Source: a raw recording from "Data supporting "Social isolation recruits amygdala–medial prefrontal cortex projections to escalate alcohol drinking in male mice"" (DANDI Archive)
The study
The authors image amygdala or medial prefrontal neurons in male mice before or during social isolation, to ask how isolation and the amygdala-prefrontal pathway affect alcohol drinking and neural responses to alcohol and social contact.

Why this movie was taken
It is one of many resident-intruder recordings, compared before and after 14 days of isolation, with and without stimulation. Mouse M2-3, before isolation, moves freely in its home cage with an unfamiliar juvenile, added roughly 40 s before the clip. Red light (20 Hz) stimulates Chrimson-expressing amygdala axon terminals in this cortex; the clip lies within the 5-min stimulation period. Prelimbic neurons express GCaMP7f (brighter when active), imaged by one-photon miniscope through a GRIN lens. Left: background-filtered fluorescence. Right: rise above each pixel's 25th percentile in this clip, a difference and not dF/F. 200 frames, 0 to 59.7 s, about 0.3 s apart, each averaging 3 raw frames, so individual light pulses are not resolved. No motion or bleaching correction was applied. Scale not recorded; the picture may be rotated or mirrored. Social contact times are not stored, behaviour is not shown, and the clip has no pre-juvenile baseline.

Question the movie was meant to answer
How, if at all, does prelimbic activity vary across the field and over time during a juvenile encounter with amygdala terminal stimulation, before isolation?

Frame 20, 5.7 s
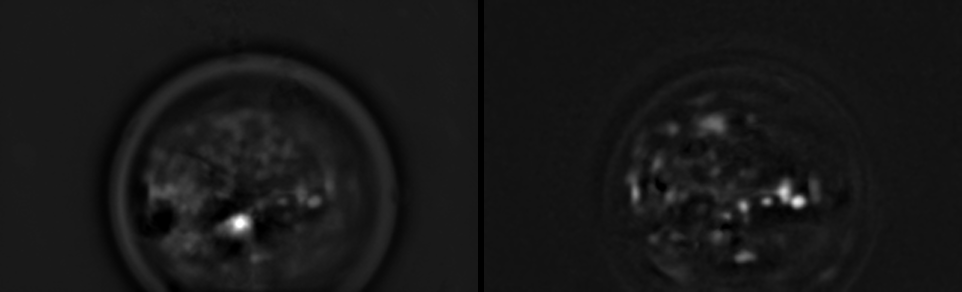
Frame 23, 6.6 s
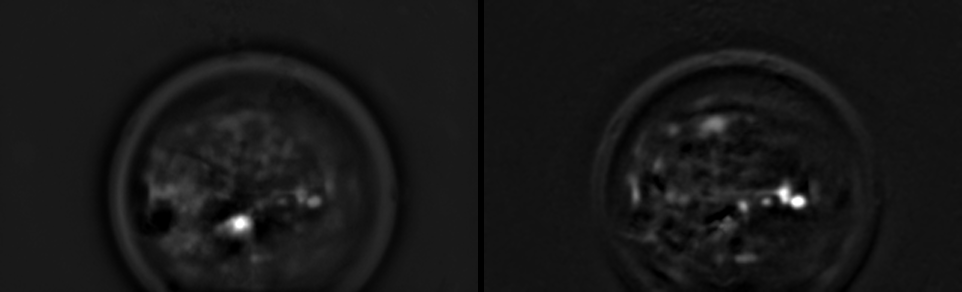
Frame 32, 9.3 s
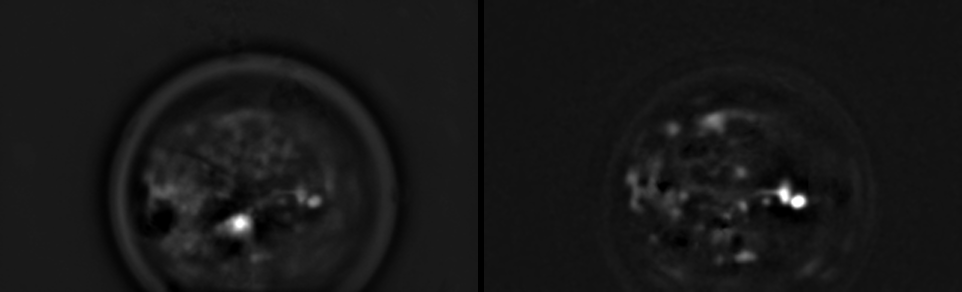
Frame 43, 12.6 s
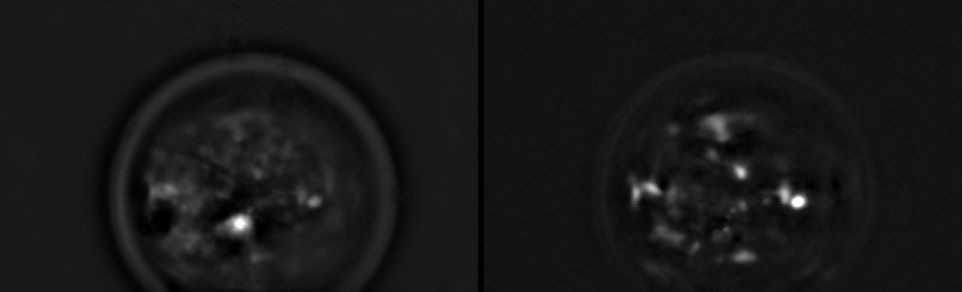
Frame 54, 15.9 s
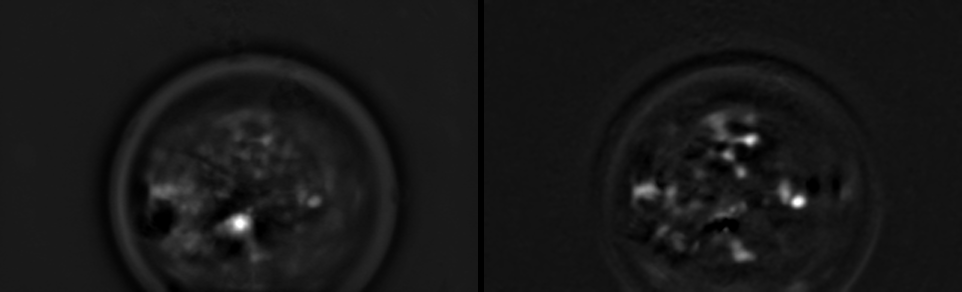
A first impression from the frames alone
Active neurons across the field each show a thin process pointing the same way, toward the cluster side. Seen: at least five separately active cells carry a thin streak on the same side. These are the upper lens-edge neuron (about 6 to 10 s), the upper-field neuron (13 to 22 s), the neuron below the row (about 27 to 31 s), the cell above the row (44 to 46 s) and the lensward cell (57 to 59.7 s). A faint line also leaves the lens-edge group at 20 to 27 s. The streaks are nearly parallel, appear with their own cell and have no equal partner on the other side. Established: on the medial wall of rodent cortex, apical dendrites run roughly horizontally toward the midline pia, so they lie across a vertical lens axis. Inference: these are apical dendrites seen side-on, the cluster side is nearer the pia, and the lens-edge cells are deeper pyramidal neurons. If so, an uncorrected one-photon recording contains laminar orientation and soma-dendrite pairs that the recorded metadata do not supply.

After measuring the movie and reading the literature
Some active prefrontal neurons show a sideways dendrite
In one minute of one mouse's prefrontal recording, three of the six neurons examined light up together with a thin process on their left, most likely a dendrite seen side-on, but blind tests over all cells did not show that processes in general point the same way.

The first reader saw thin streaks attached to separately active prelimbic neurons, all on one side, and read them as apical dendrites revealing how the cortex lies under the lens. The shared side did not survive blind testing: 8 left against 6 right among 33 event peaks (p 0.79), and no left-right difference over 39 soma seeds (p 0.98).

The streaks are clear in three of six sources examined. The best belongs to the neuron that switches on in the last three seconds: a bowed line about 100 pixels long runs left across the lens centre and brightens as the soma does, while the mirror position does not. One stretch was already bright before the soma rose, and the clip ends before any decay. The upper-field neuron has a shorter leftward streak that follows its soma (r 0.94), with nothing opposite. The lens-edge pair has a bright left line from 6 to 10 s, but its middle part brightens again on its own schedule and must contain another source. The other three are a stub, a cell with nearly equal sides, and a faint line. One upper cell has a rightward tail and another source has arms both ways.

Could processing have made these? Averaging three frames and subtracting a percentile baseline should not draw a curved line that follows one cell. The spatial filter darkens both flanks, however, and may hide weak opposite processes. Tissue moves by only 0.06 pixel and the authors motion-corrected, so motion is unlikely for the three clear cases; it does affect faint horizontal lines. The one-minute excerpt limits each cell to one or two events.

A dendrite is the best explanation for the three cases. That they are apical, that left is towards the pia, and that edge cells are deep are untested inferences; histology, rotation and cell type are not in the record.

In five movies from four other mice, the side bias repeated in none by the soma-seeded test; one paired ray score (M2-1, p 0.025, uncorrected) leaned left. Two mice look more sideways than vertical, but left against the better vertical direction was not significant in any movie. The near-horizontal axis in all six movies is confounded with jitter.

The paper, searched by keyword, extracts neurons with CNMF-E and excludes abnormal shapes; I found no dendrite analysis. The nearest paper opened, PMC9537509, images neurons in similar tissue without dendrite orientation in the passages seen. What is left is modest: three soma-process pairs. The next test is the full session beside the implant histology in Extended Data Fig. 10.

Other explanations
(a) Chance overlap of separate sources (other cells' dendrites, axons, out-of-focus cells): ~12% for the clear cases as a whole, likely for the middle of the lens-edge line, whose second rise does not match its brightest cell, possible for the part of the last line already raised at frames 184-186, and likely for several blind hits that look like neighbouring spots. (b) Axons or basal dendrites rather than apical: ~25%; not separable here. (c) Motion or filter-edge artefact: ~5% for the clear cases, substantial for faint lines. Shift is 0.06 px and process-shift correlations are at most 0.29 for the clear cases and 0.45 for the faint line; but jitter alone gives horizontal ridges in this movie, R 0.30. The band-pass surround darkens both flanks and can hide a weak opposite process, so 'nothing on the other side' is weaker than it looks. (d) Lens aberration tails pointing to the centre: ~5%. Right-side cells do point centrewards, but the longest line crosses the centre, the upper cell's streak is horizontal where its radius is near-vertical, and nearby cells lack streaks. (e) The common direction is the reader's selection of conspicuous cells: likely, ~60%, given 8 left to 6 right and p=0.98.

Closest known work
Nearest opened: PMC9537509 (by keyword), one-photon GCaMP7f imaging of mouse mPFC/PrL through a 1-mm GRIN lens. Same: preparation and indicator. Differs: reports neuron footprints in two focal planes; no dendrite orientation appeared in the passages seen. Left as new: only the three soma-process pairs in this recording, and the untested idea of reading orientation from them. Also opened by keyword: PMC12068630, GRIN implantation for PrL, no orientation result in the passages seen; PMC7384547, curation of CNMF-E footprints, not about dendrites. Seen in search results only, not opened: PMC12318034, two-photon miniscope resolving dendritic transients in retrosplenial cortex; PMC12102176, three-photon imaging of dendritic spines in mPFC; PMC10192216, pyramidal somata and apical dendrites in visual cortex. The search covered titles and abstracts only, so it cannot show that no one has done this.

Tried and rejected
Registering on the lens ring: rejected, ring and tissue shifts are anticorrelated (-0.92) while tissue is stable at 0.06 px. Unconstrained NMF: recovered the long last process and edge/upper streaks, but components mixed cells. Ridge-orientation histograms: axes within 12 deg of horizontal in six of six movies, rejected as replication because jitter ridges are also near horizontal (axes -1 to 11 deg, all six) and motion regression removes or moves the axis in three of five other movies; those regressors included ring brightness and may also remove signal. Outside-lens orientation was weak (R 0.01-0.09), against a strong sensor-wide pattern. Cell-poor left side as layer 1: horizontal ridge weight on the left was only 0.07 and 0.05 of the right in M2-1 and M1-3, so the line fans seen there are faint and were not paired with somata. First ridge script failed. A first seeded-correlation map peaked at 165 deg in both movies but was negative overall, so it was replaced by a check.

